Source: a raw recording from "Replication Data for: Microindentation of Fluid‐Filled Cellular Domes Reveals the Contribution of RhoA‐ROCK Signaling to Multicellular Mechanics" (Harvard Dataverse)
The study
The authors indent fluid-filled domes, places where a cultured cell monolayer lifts off the dish, with a micro-tensiometer to test the role of RhoA-ROCK signalling in multicellular mechanics. Cell type and species are not stated; a lab sheet suggests iPSC-derived choroid-plexus-like epithelium (inferred).

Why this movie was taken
It belongs to a permeability assay with 4 kDa dextran, in which nine fields were each recorded twice at '0hr' and twice at '2hr' of Rho activator (probably Rho Activator II; dose unknown), with no untreated time-matched control. This is field 6, last of four recordings, begun 183 min after the first baseline began, with higher detector gain and possibly changed focus. Live monolayer, top view. Grey is 488 nm-excited fluorescence, inferred to be dextran; darker areas then have less dye in the optical section. No cell label is recorded, domes are not annotated, and the bright specks are unidentified. One confocal plane, 4x/0.2 NA, 3.04 µm/pixel (field 3.1 mm), binned 2x2; 15 frames, 86 s apart, 0 to 1198 s. Dextran and drug addition times are not recorded; no stimulus is recorded during filming. Contrast is fixed within this movie, specks clipped; brightness cannot be compared between movies.

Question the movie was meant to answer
Does the distribution of dextran signal across the monolayer change over 20 min at nominal 2 h of Rho activator, and where?

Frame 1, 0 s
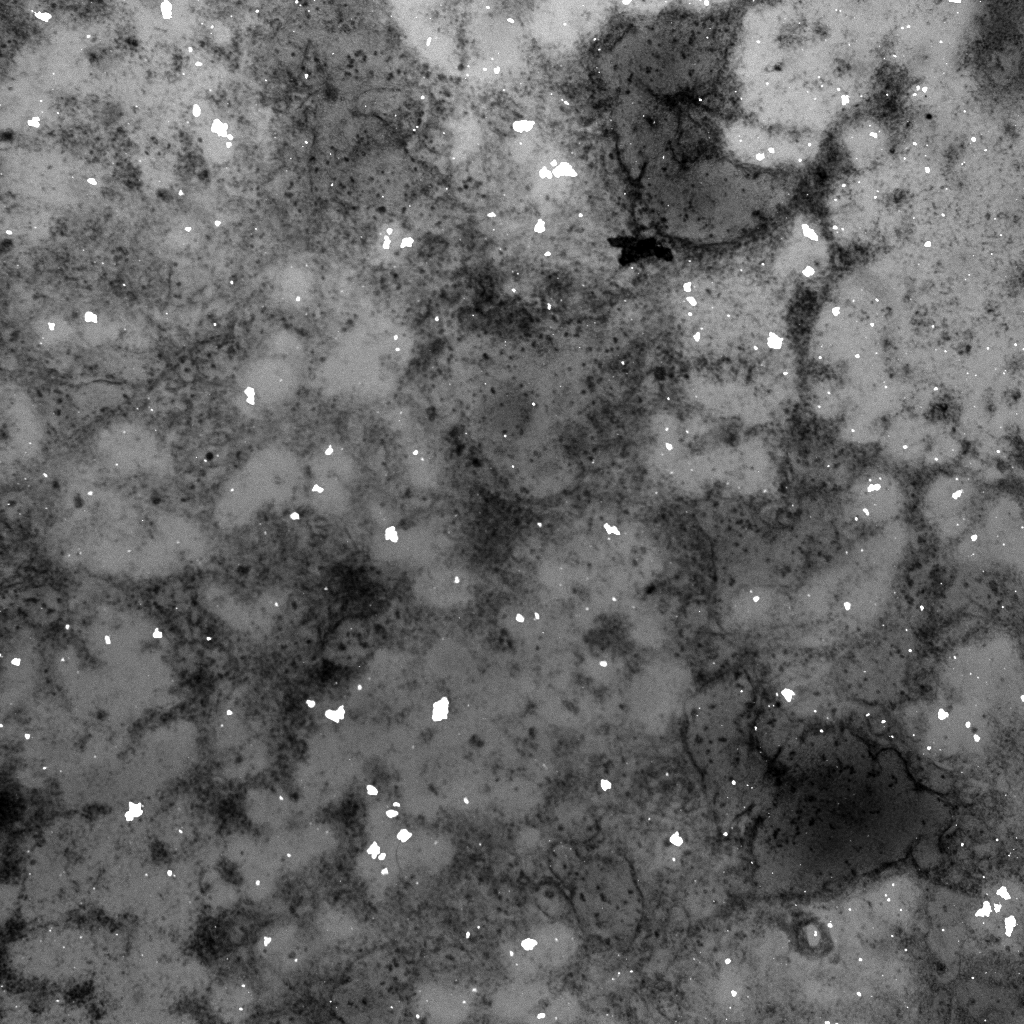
The culture is a living epithelial sheet, probably choroid-plexus-like, whose cells form a barrier between the medium and the fluid beneath them. In epithelia generally, ion pumping draws water across the sheet while tight junctions limit back-leak, so trapped fluid can lift cells off the dish as a dome. Small dextran that crosses such a sheet goes mainly between cells. RhoA acts through ROCK and myosin II to tension the junctional actin belt, and sustained activation can either brace junctions or pull them open. The experiment asks whether the dextran distribution shifts over 20 min of presumed Rho activation.

At the start, the sheet already divides the dye unevenly. Smooth, dye-rich patches hundreds of micrometres wide lie between mottled, dye-poor tracts, where cells probably displace dye from the optical section. Two larger dye-poor compartments, one roughly 0.6 mm across with an especially dark core, are bordered by dark branching lines that may be folds in the sheet. They could be domes still excluding dextran, or tissue raised into the focal plane; the bright patches could be medium above low-lying cells or dye already under lifted ones. A single frame shows no leak rate, and without an untreated control this pattern cannot be assigned to the drug.

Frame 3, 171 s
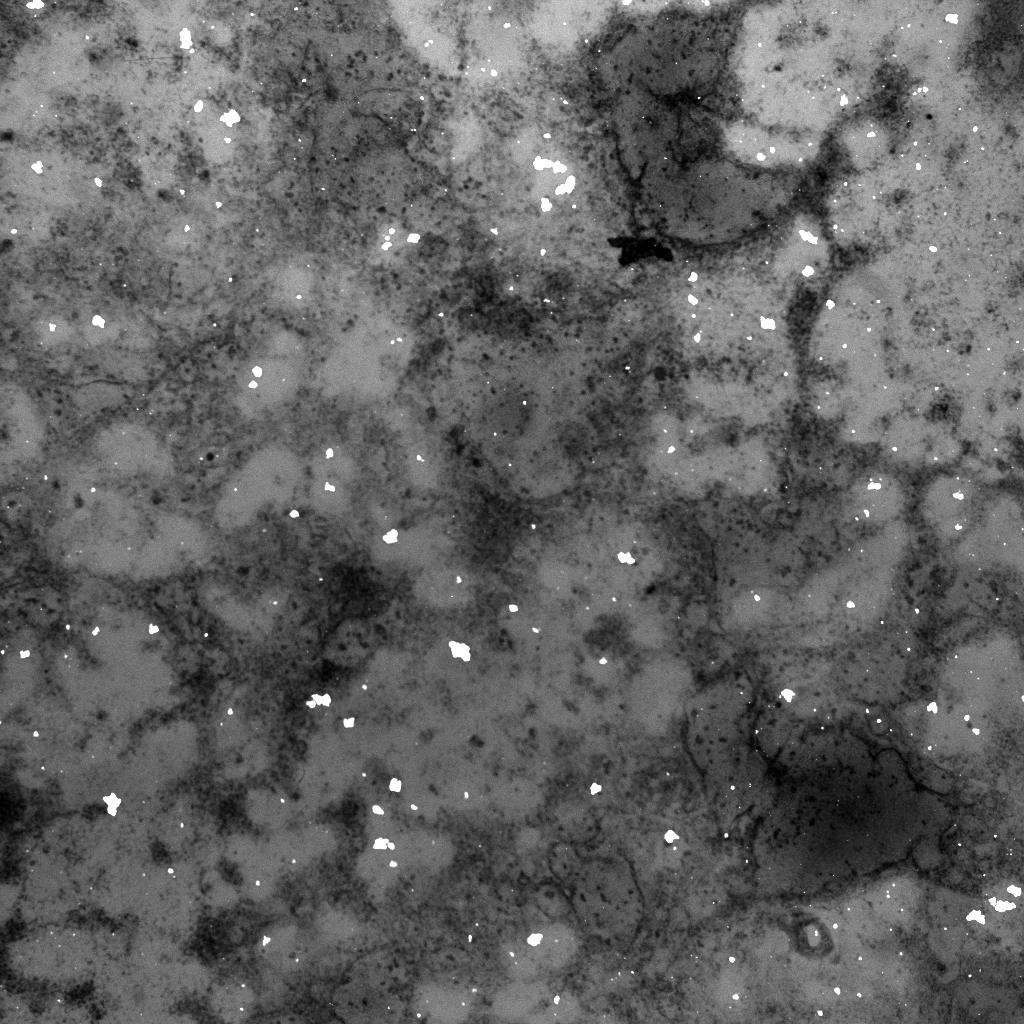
The sheet is holding its shape and nearly holding its dye pattern: over these three minutes the fold-like lines, the mottled cell tracts and the edges of both dye-poor compartments stay in place. No dome visibly collapses and no tract visibly contracts at this resolution. The darkest core gains at most about 4% relative to the dye-rich patches, because the field dims slightly while the core does not; that is too little to call filling. A 4 kDa dextran should diffuse roughly 200 µm in open fluid in this time, so the sharp edges are unlikely to be free gradients. Either sealed cells separate the fluids, or the contrast reflects how much tissue displaces dye in the section. Near-stability therefore fits an intact barrier but does not prove one.

Only the bright bodies travel, some by more than 100 µm, in differing directions and with changing outlines, while the cells stay still. They are therefore probably loose aggregates in moving fluid rather than part of the sheet. Slow convection could carry them; ciliary flow is possible if these are choroid plexus cells, but no cilia are resolved.

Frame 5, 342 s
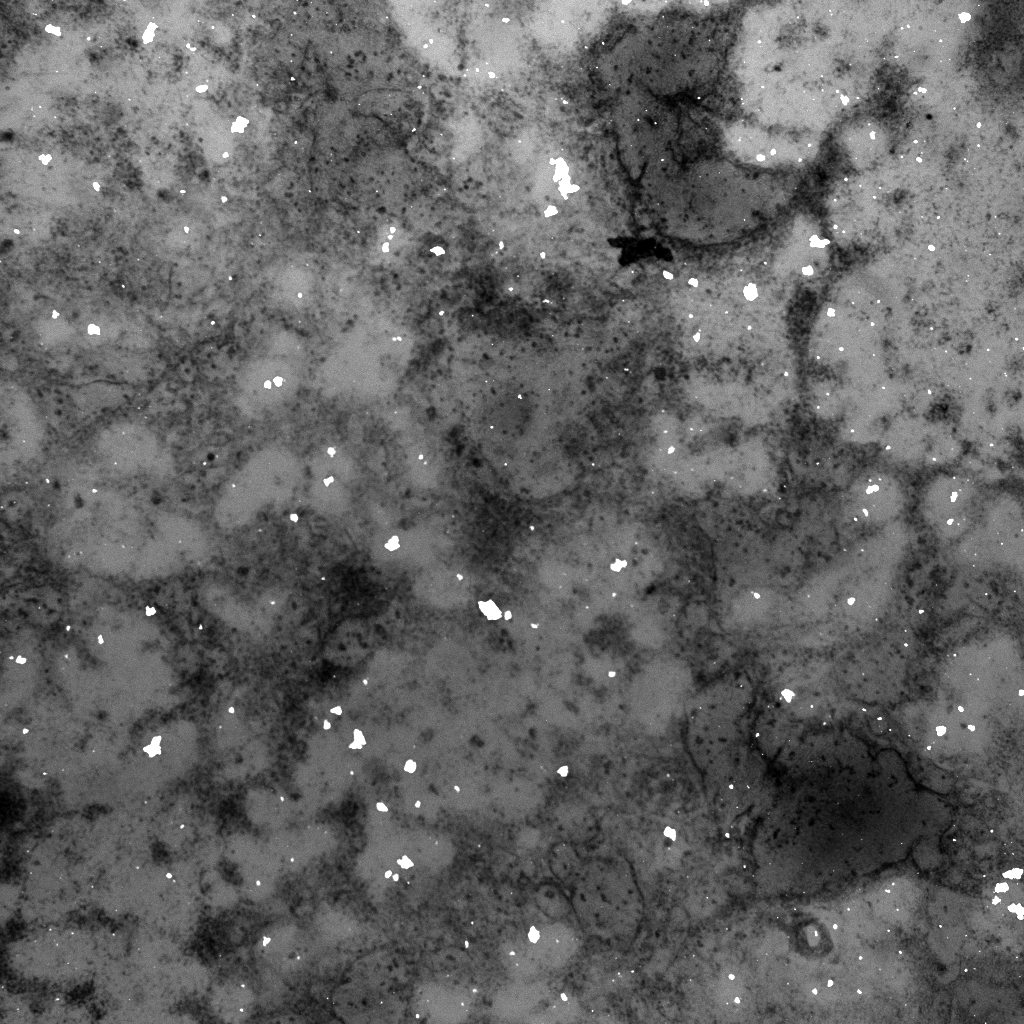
The lower-right compartment begins to take up dye signal, although the sheet keeps its architecture. By 342 s its dark core has gained about 8% relative to the dye-rich patches and the whole compartment about 4%, while equally dim tissue elsewhere has not changed. Slow entry of dextran, between cells or through a local gap, would do this; a slight sag of the roof could too, although its borders stay fixed. The change is small and neither compartment collapses. The core's soft-edged shape is separately informative: unhindered 4 kDa dextran would diffuse roughly 300 µm in this time, about the compartment's half-width, and blur a free gradient. Its persistence suggests a height effect, perhaps cells lifted over dye-poor fluid. That fits a dome, but without a side view it remains a guess.

The bright bodies move unevenly. One large aggregate slows from about 1.4 to 0.4 µm/s while another speeds up to about 2 µm/s, and others barely move. These peaks exceed typical animal-cell crawling, so fluid probably carries them, but uniform convection alone no longer explains the motion; local eddies, ciliary currents or intermittent sticking to the cells are plausible.

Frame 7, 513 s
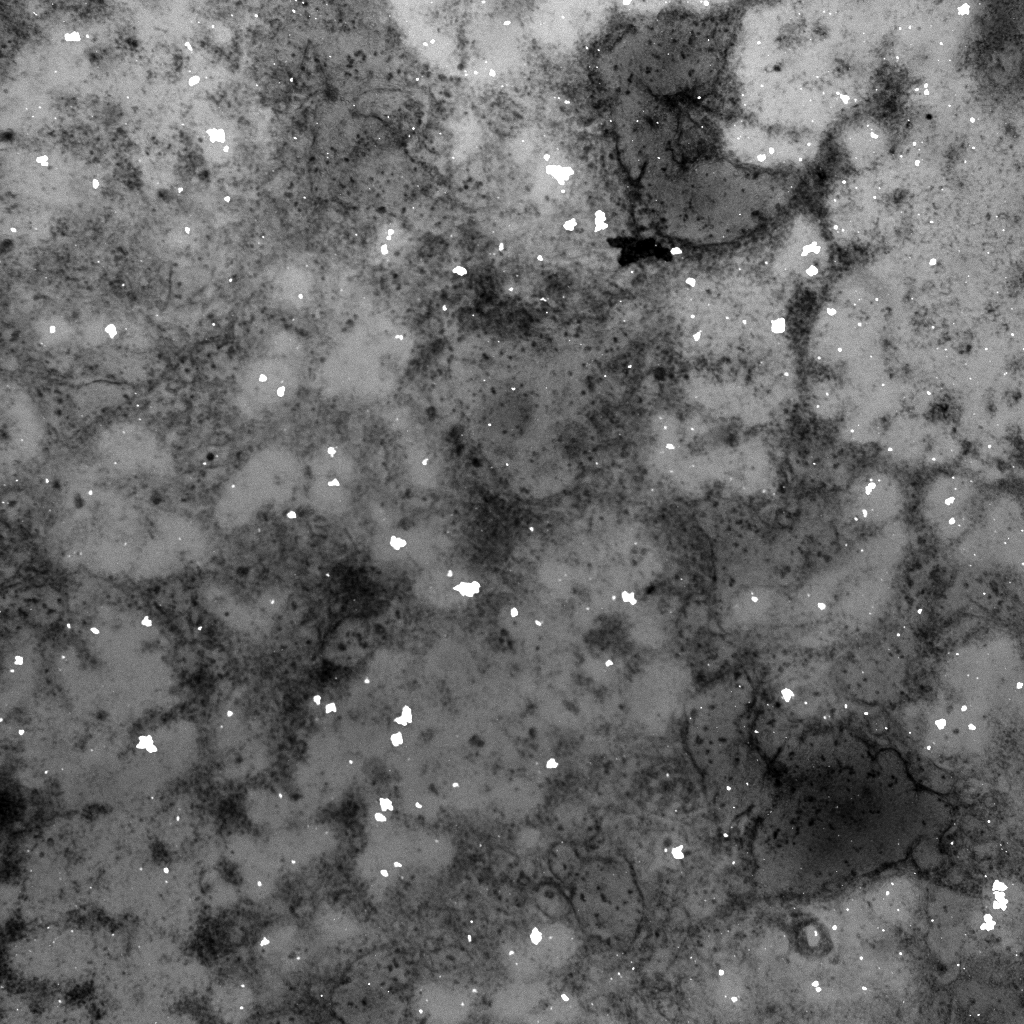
The lower-right compartment is filling slowly with dye signal. At 513 s its core has gained about 15% on the dye-rich patches since the start and the upper compartment about 4%, against roughly 1% in equally dim tissue, so this exceeds the small brightening of the whole field. Both compartments keep their outlines and fold-like lines, which favours dextran entering a standing dome over collapse; slow changes in height are not excluded. The core is still the darkest part. By now free dextran could have spread roughly 350 µm, so its survival as a shape probably reflects height, while its rising signal points to a leak.

The loose aggregates now show where the motion does not come from: one shared current. The largest one mid-field travels about 130 µm in 86 s, then turns back roughly 60 µm while changing outline as if tumbling, yet the small body beside it barely moves. Nearby, two aggregates approach each other from about 180 to 75 µm. Local vortices, shear at different heights or intermittent sticking could do this. Cilia on the sheet, or on detached ciliated cell clumps, are possible drivers but remain a guess. This motion therefore says little about RhoA or barrier state.

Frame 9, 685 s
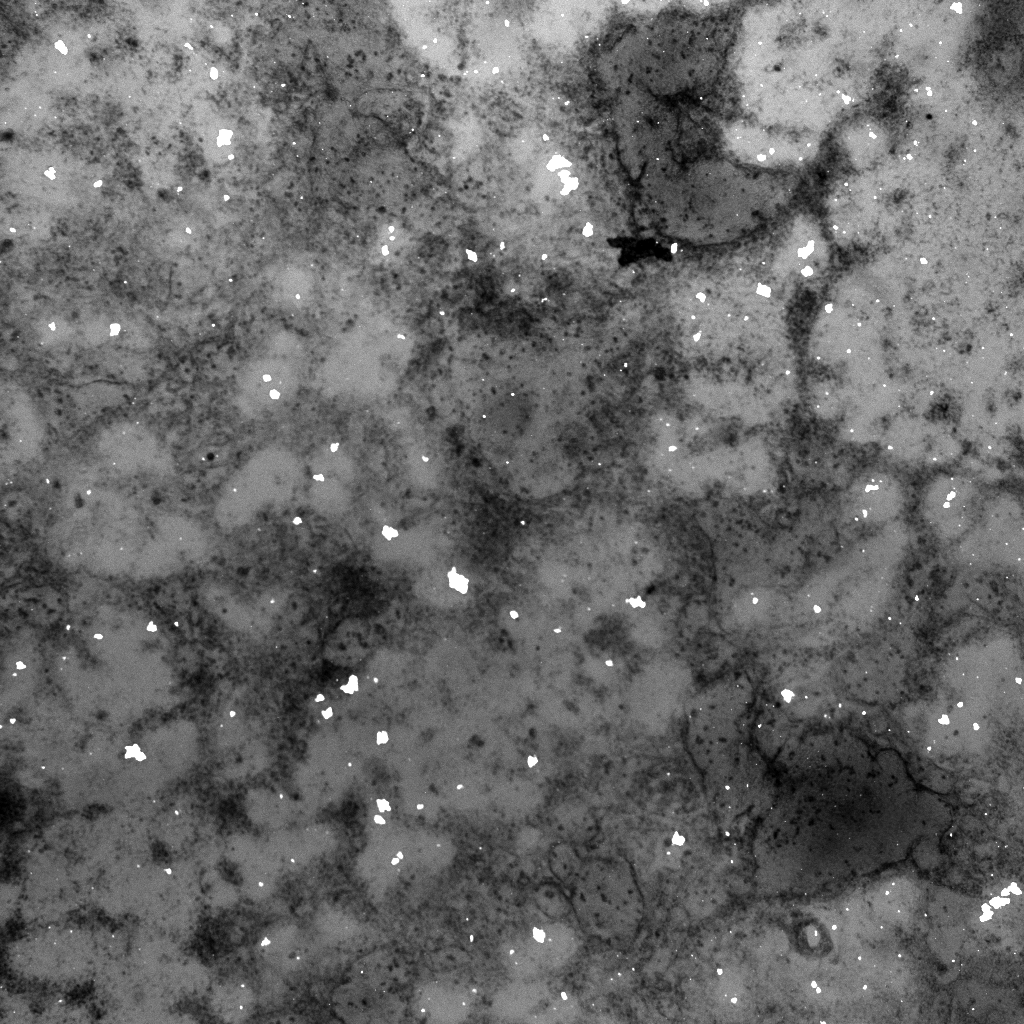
Dye signal keeps building inside the lower-right compartment: at 685 s its core is about 20% brighter relative to the dye-rich patches than at the start, and the upper compartment about 5%, while equally dim tissue has gained less than 2%. The fold-like borders have not moved and no contraction is visible, so the simplest reading is slow net entry of dextran beneath a roof that stays up. Which route it takes, and whether Rho drives it, cannot be seen.

The loose aggregates behave as separate, weakly adhering bodies. The pair that had closed to about 75 µm first moves off together, by roughly 100 and 145 µm. It then splits to nearly 190 µm as the larger body continues toward the mottled cells and the smaller one apparently turns back, assuming I matched them correctly between frames. Next to the upper compartment, another aggregate apparently joins a large neighbour and still abuts it at 685 s, while nearby bodies shift little. The first encounter therefore formed no lasting bond; the second might yet. Local eddies with intermittent sticking remain plausible, but self-propelled ciliated clumps cannot be excluded.

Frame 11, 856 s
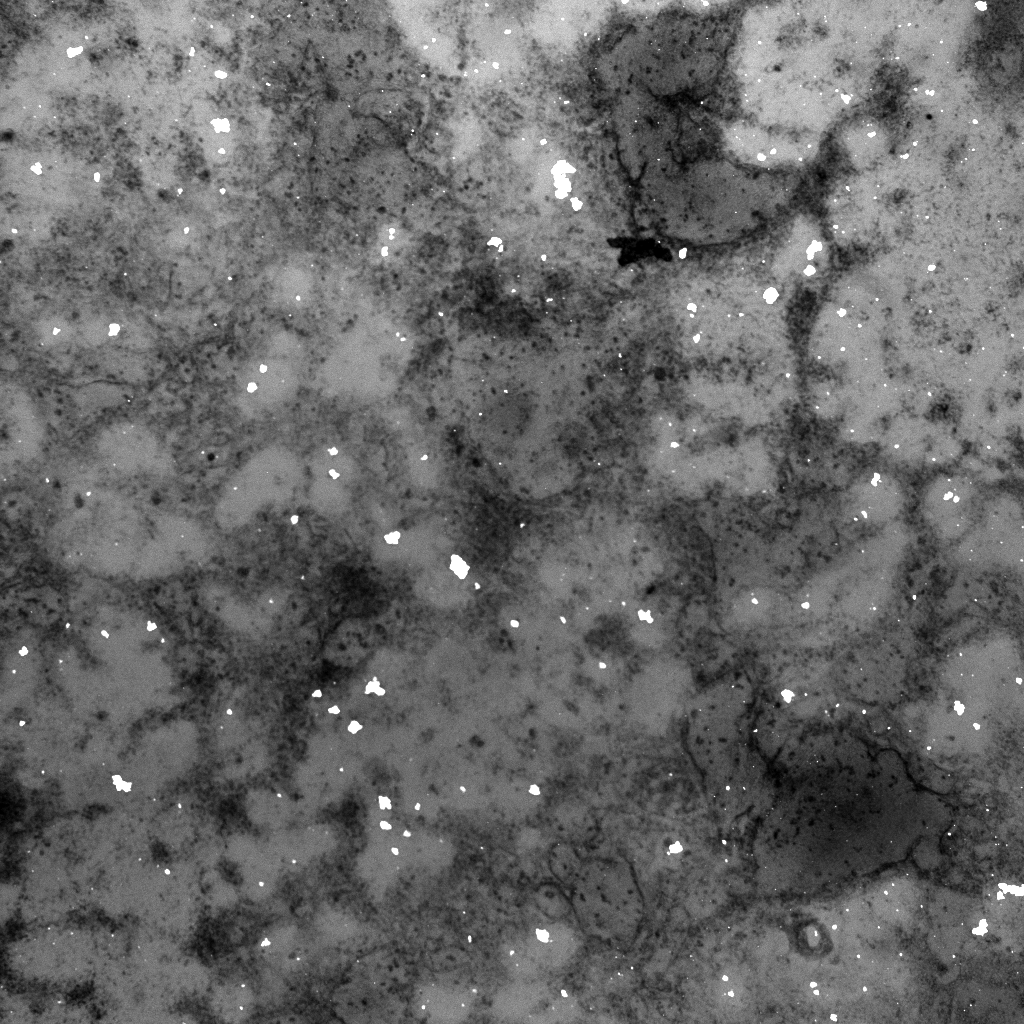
The lower-right compartment goes on gaining dye signal while its roof and fold-like borders stay in place. At 856 s its core stands about 25% above its starting level relative to the dye-rich patches, and the upper compartment 5 to 6%, against about 2% in equally dim tissue. The gain has been steady since about 300 s, as expected of a slow leak rather than sudden rupture; no dome visibly collapses. The measurement does not show whether RhoA-driven tension opened the path.

The loose aggregates keep joining and parting above still cells. Beside the upper compartment, the joined bodies remain together and compact into one elongated mass, and a third moves about 80 µm until it nearly touches them, so this contact is more durable than the pair near the mottled cells. That pair narrows from about 190 to 130 µm as the smaller body moves back, then keeps its spacing as the larger one advances about 80 µm. Near the field edge, a body separates from a chain by 770 s and then barely moves.

Such stop-start motion fits weak adhesion in local flow, though ciliated clumps remain possible. It does not report junction permeability.

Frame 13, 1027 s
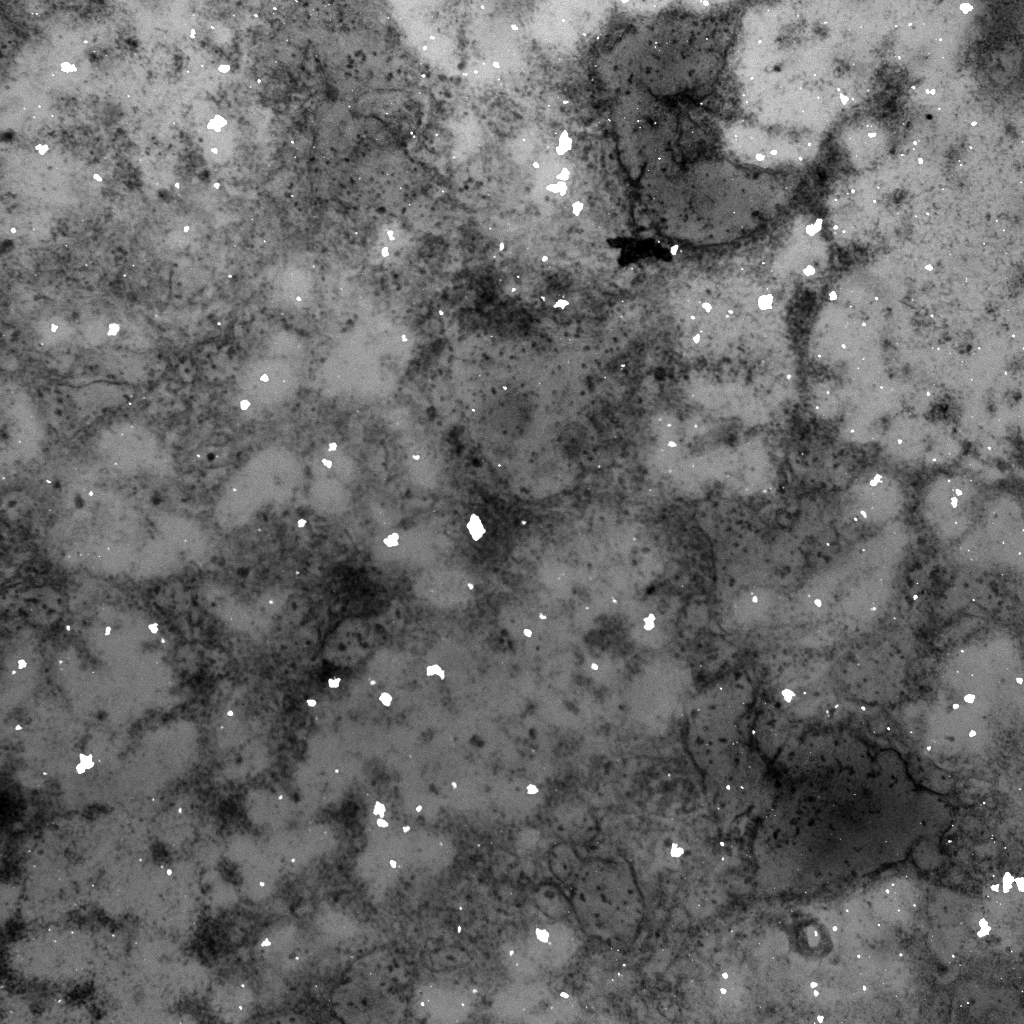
Dye signal continues to enter the lower-right compartment: by 1027 s its core has gained about 30% on the dye-rich patches since the start, and the upper compartment 6 to 7%, against about 3% in equally dim tissue. The core remains the darkest part and the fold-like borders are fixed. The rise is confined within those borders, so it probably reports dextran reaching an enclosed space; the persistent core shape still favours a height effect.

I called the contact beside the upper compartment more durable, but that mass, intact at 941 s, has since split into pieces about 120 µm apart. Adhesion there was temporary after all. The pair near the mottled cells drifts the same way, but the larger body goes farther (about 190 versus 120 µm), widening their gap to roughly 170 µm. The largest mid-field body moves about 130 µm, then turns sharply for another 85 µm, while its neighbour shifts about 35 µm and returns. Local eddies with intermittent sticking still fit; self-propelled ciliated clumps remain possible.

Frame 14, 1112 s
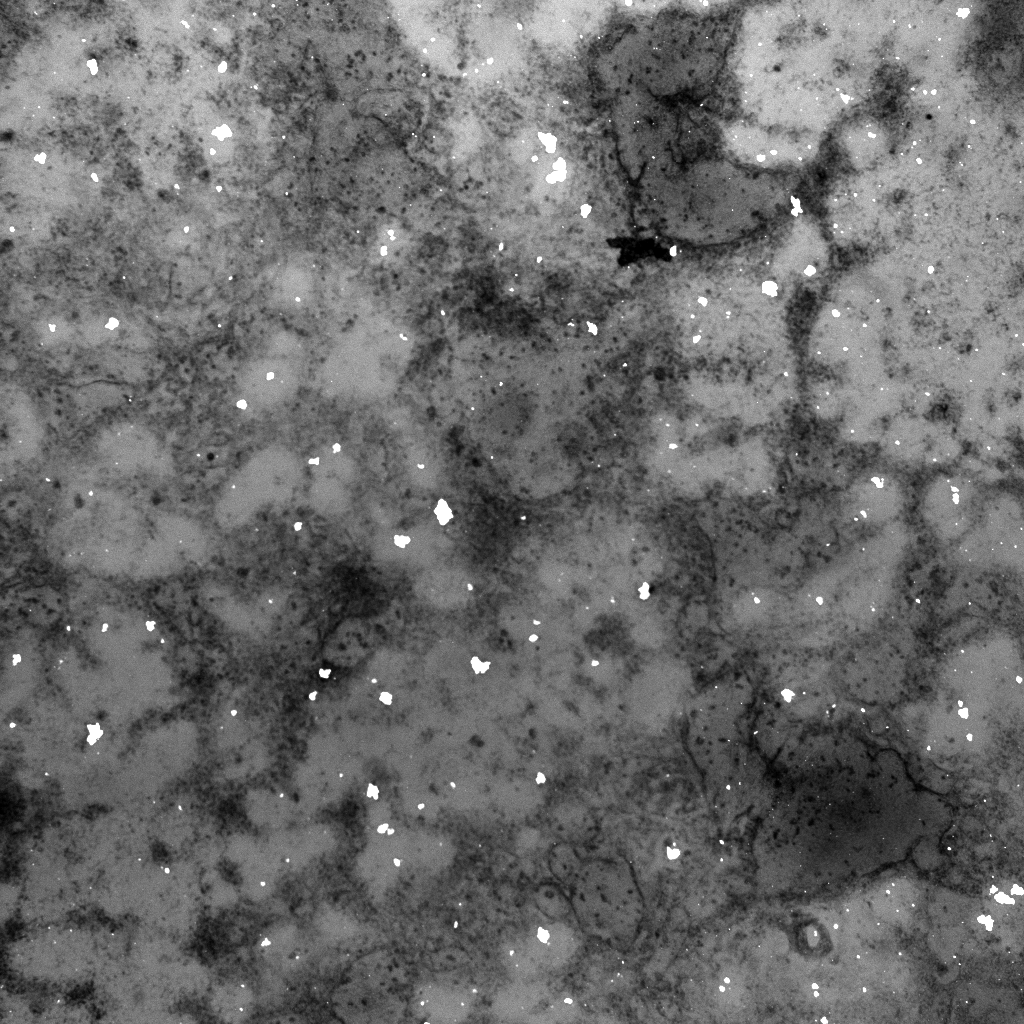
The lower-right compartment keeps filling: at 1112 s its core has gained about 34% on the dye-rich patches since the start, the upper compartment about 7%, and equally dim tissue less than 4%. The fold-like borders remain in place, so there is slow dye gain without visible rupture or contraction. This is what a modest leak into a standing dome would give, though no frame shows the entry point.

The loose bodies are still being driven. The largest mid-field body moves about 110 µm toward its neighbour, while another aggregate roughly 450 µm away travels about 135 µm the opposite way. Most of the smallest specks around them barely move. Simple flow should carry small bodies too, unless they are stuck to cells or sit in slower fluid near the surface, so large clumps may reach faster fluid or propel themselves, perhaps with cilia.

Contacts remain reversible: beside the upper compartment the separated pieces draw back to about 90 µm, while a touching pair lower in the field parts to about 120 µm and one member apparently meets a smaller body.

